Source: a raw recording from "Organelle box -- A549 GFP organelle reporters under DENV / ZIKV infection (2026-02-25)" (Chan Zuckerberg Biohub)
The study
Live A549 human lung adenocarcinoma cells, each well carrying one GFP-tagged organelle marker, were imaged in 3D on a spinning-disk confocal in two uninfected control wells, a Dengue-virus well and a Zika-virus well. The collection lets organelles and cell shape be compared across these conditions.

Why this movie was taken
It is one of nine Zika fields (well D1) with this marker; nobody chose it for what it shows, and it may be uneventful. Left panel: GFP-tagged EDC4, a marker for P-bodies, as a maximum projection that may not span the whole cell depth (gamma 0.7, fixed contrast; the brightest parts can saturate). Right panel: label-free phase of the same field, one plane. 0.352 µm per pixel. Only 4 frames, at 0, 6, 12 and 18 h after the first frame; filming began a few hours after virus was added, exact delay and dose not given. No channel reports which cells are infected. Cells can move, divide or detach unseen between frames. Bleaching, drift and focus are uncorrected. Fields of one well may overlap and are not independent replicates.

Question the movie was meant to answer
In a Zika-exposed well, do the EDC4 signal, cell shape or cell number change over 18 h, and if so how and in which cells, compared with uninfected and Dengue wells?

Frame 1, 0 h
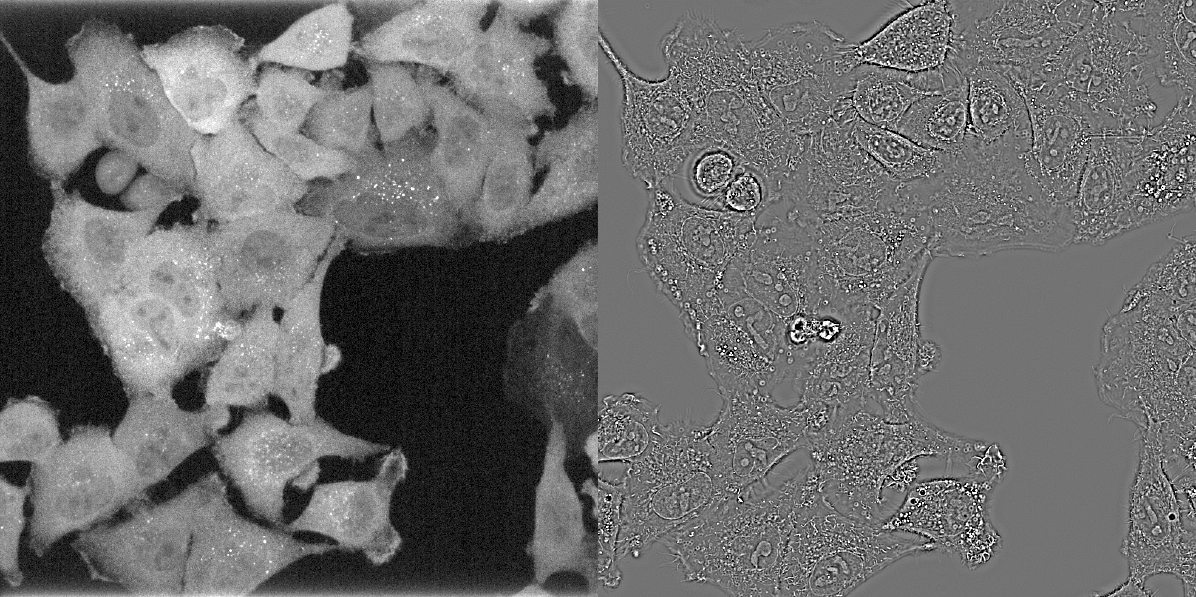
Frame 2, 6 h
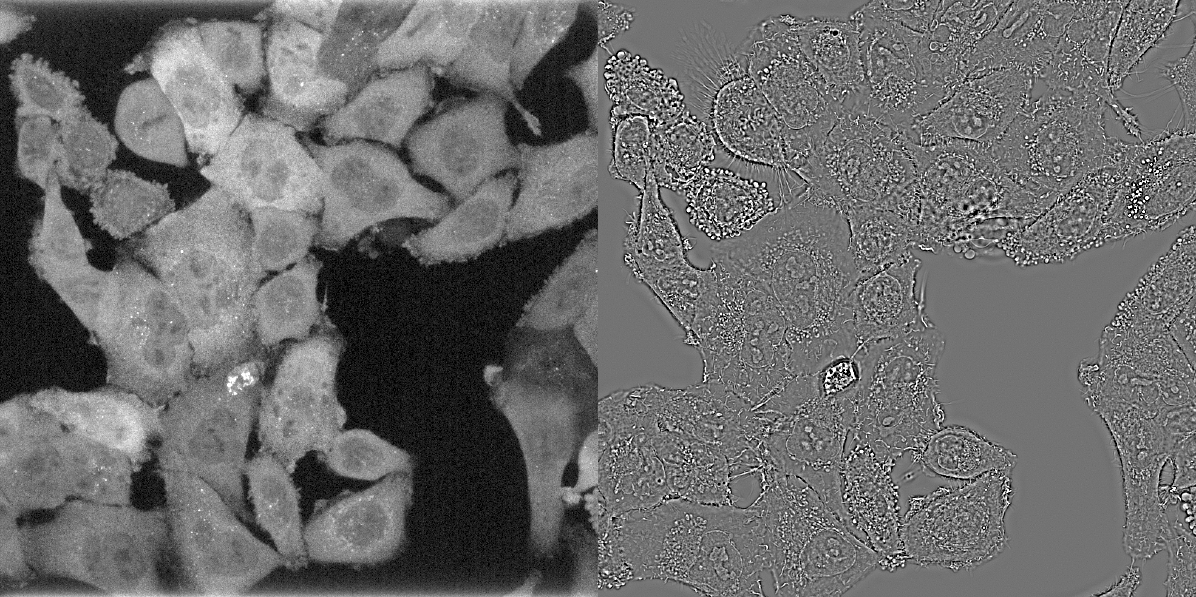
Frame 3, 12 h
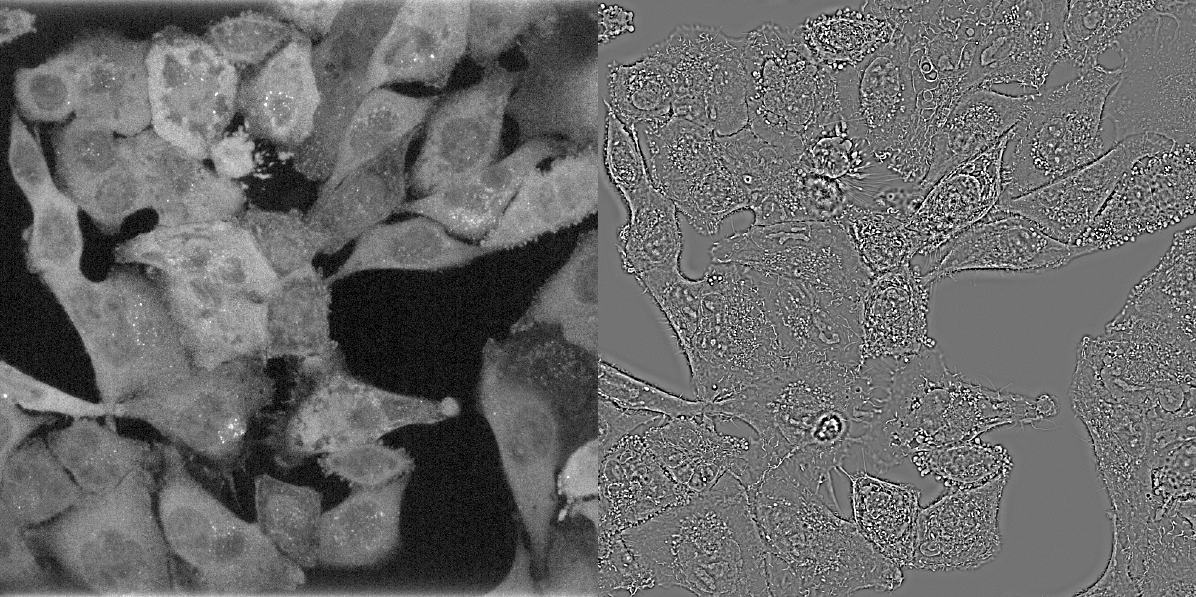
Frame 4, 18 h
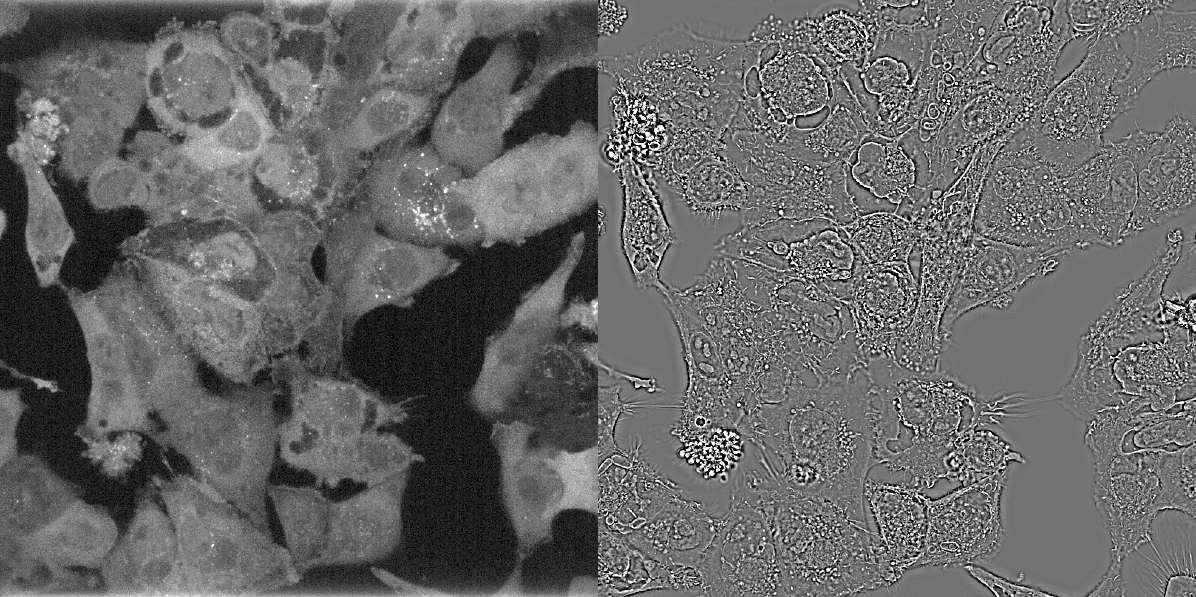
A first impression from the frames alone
Giant EDC4-poor spaces separate the nucleus and nearby cytoplasm from a thin outer rim. At 12 h one upper cell has irregular EDC4-poor spaces around its nucleus. By 18 h several cells in the same island have smooth crescents, outlined in phase, around a body about 25 µm across that still holds granular cytoplasm and some P-bodies. The crescents stay brighter than bare substrate, as expected for fluid-filled spaces with thin cytoplasm above or below. Zika is known to swell ER into vacuoles, but such a coherent near-circumferential cleft is more ordered than scattered vacuoles. Inference: small spaces may fuse around the nucleus, or the perinuclear cytoplasm may contract away from the cortex. A second Zika field has large spaces and two uninfected fields have none as large, but there is one well per virus and no infection marker.

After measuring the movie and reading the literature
Giant vacuoles beside the nucleus, Zika well
At 18 hours about 18 cells across three fields of one Zika-exposed well contain large clear vacuoles, which in about 4 of them run at least half-way round the nuclear region, while none that large was seen at 12 or 18 hours in two uninfected fields or one Dengue field.

Large vacuoles are present at 18 h in about 18 cells across three of three Zika fields opened (about 6, 8 and 4; by eye, not blind). All three fields come from one well, and no marker shows which cells are infected, what membrane bounds the spaces, or whether they are closed in z. Those tests cannot be run here, so virus as the cause and ER as the origin are untested.

In the main field, one upper cell at 12 h has irregular EDC4-poor patches; at 18 h the cell in that place has large crescents around a granular body about 25 um wide. The spaces are about 2.5 times dimmer in EDC4 than the bodies they surround. In mid-field they are about four times brighter than bare glass, as expected for a lumen with thin cytoplasm above or below; near the top edge a bare corner is as bright as the crescents, so that argument fails there. A maximum projection cannot create a dark space, and phase, a single plane, shows the same borders, but projection could superpose two cells or hide an opening.

The first reader's 'coherent near-circumferential cleft' needs narrowing. The one cell unwrapped shows several compartments with EDC4-positive septa at a radius near 14 um, not one cleft. Only about 4 of 18 cells have spaces reaching half-way or more round the body; the rest have crescents or separate vacuoles.

At 18 h the detected space was 1.9-3.8% of cell area in three Zika fields against 0.15-0.29% in one Dengue and two uninfected fields; the largest object was 90-246 against 13-40 um2. The time course is weaker: the same detector gave a 109 um2 object in Dengue at 0 h, 59-73 um2 in uninfected fields at 12 h and 196 um2 in ZIKV_7 at 6 h, none individually checked. By eye, control fields were inspected at 12 and 18 h and show no such spaces, apart from one foamy Dengue cell with small vacuoles.

The best explanation is the vacuolization already described for Zika, reported as ER-derived and paraptosis-like; the 2017 primary paper could not be opened. Endolysosomal vacuoles would look the same. Cell-in-cell remains possible for the single ring cell. One A549 study reports shrinkage and blebbing instead.

What may remain new is the ring-like layout in a minority of cells in A549. A vimentin cage or concentrated replication compartment (abstracts) could produce it, but so could crowding. The archive record has no paper. Its NCLN (ER) and ATP1B3 (plasma membrane) wells, plus infection staining and replicate wells, would test it.

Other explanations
1) Endolysosomal or macropinocytic vacuoles, virus-linked: about 12%. They would look the same in these channels; only the literature favours ER.
2) Cell-in-cell as the general explanation: about 3%; about 10% for the one ring cell, which has a nucleus-like pale disc in adjoining bright cytoplasm (about x243 y132). Against: septa, scattered 12 h patches, and cells with ordinary discrete vacuoles.
3) Perinuclear cytoplasm contracting from the cortex: about 10% as sole cause; may accompany vacuoles. For: compact rounded bodies with scalloped edges. Against: closed outlines and septa.
4) Stress of this one well unrelated to virus: about 10%. Two uninfected wells and the Dengue well lack it, but there is only one Zika well.
5) Gaps between cells, thin lamella, focus or projection artefact: under 3% for the large spaces. A maximum projection cannot darken a filled region, and the single-plane phase image shows the same borders. It could, however, superpose two cells at different heights, hide or narrow a space, or miss that a space is open above if the stack did not span the cell.
Rivals 3 and 4 can overlap with others, so figures are approximate.

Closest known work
Nearest paper opened: PMC6971992 (passages), a review stating that time-lapse and electron microscopy showed extensive ER-derived vacuoles in Zika-infected cells ending in paraptosis-like death. Same phenomenon; what is left as new is at most the half-ring or ring layout in about 4 cells and its occurrence in live A549.
PMC5470047 (Monel 2017, EMBO J), the primary report: tried, not in the open collection; its figures are unchecked and may show this layout.
PMC9555206 (opened, passages): vacuoles in Zika-infected neural progenitors; says the 2017 work used HeLa, foreskin fibroblasts and astrocytes. Same kind, different cells.
PMC7508361 (opened, passages): paraptosis-like vacuolization in Zika-infected human myoblasts. Same kind, different cells.
PMC7349056 (opened, passages): Zika-infected A549 described as shrinking and blebbing at about four days; no hit for vacuoles. Same line, different picture.
PMC13288479 (opened, passages): Zika/West Nile replication vesicles cluster on one side of the A549 nucleus; no vacuole ring in passages read.
PMC10754076 (opened, passages; abstract): flaviviruses concentrate ER in a perinuclear compartment; link to the granular body untested.
PMC12968617 (abstract only): vimentin shrinks to a cage in Dengue/Zika infection; link untested.
PMC11496782 (opened): live phase imaging of Japanese encephalitis virus in Vero cells; convoluted membranes, not giant clear vacuoles.

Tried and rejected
First detector missed the obvious crescents and flagged the vignetted top edge and borders; not used. Second finds the visible large cases at 18 h but misses small ones and hits borders and nuclei; its large objects at earlier times in control fields were not inspected, so it supports the 18 h contrast only, not a time course. Gap, cell-in-cell and focus readings were tested by intensity, one polar unwrapping and comparison of fields. Not done: blind scoring, total cell counts, polar unwrapping of more cells, inspection of 0 and 6 h in ZIKV_3, Dengue and uninfected fields, the four unopened movies.

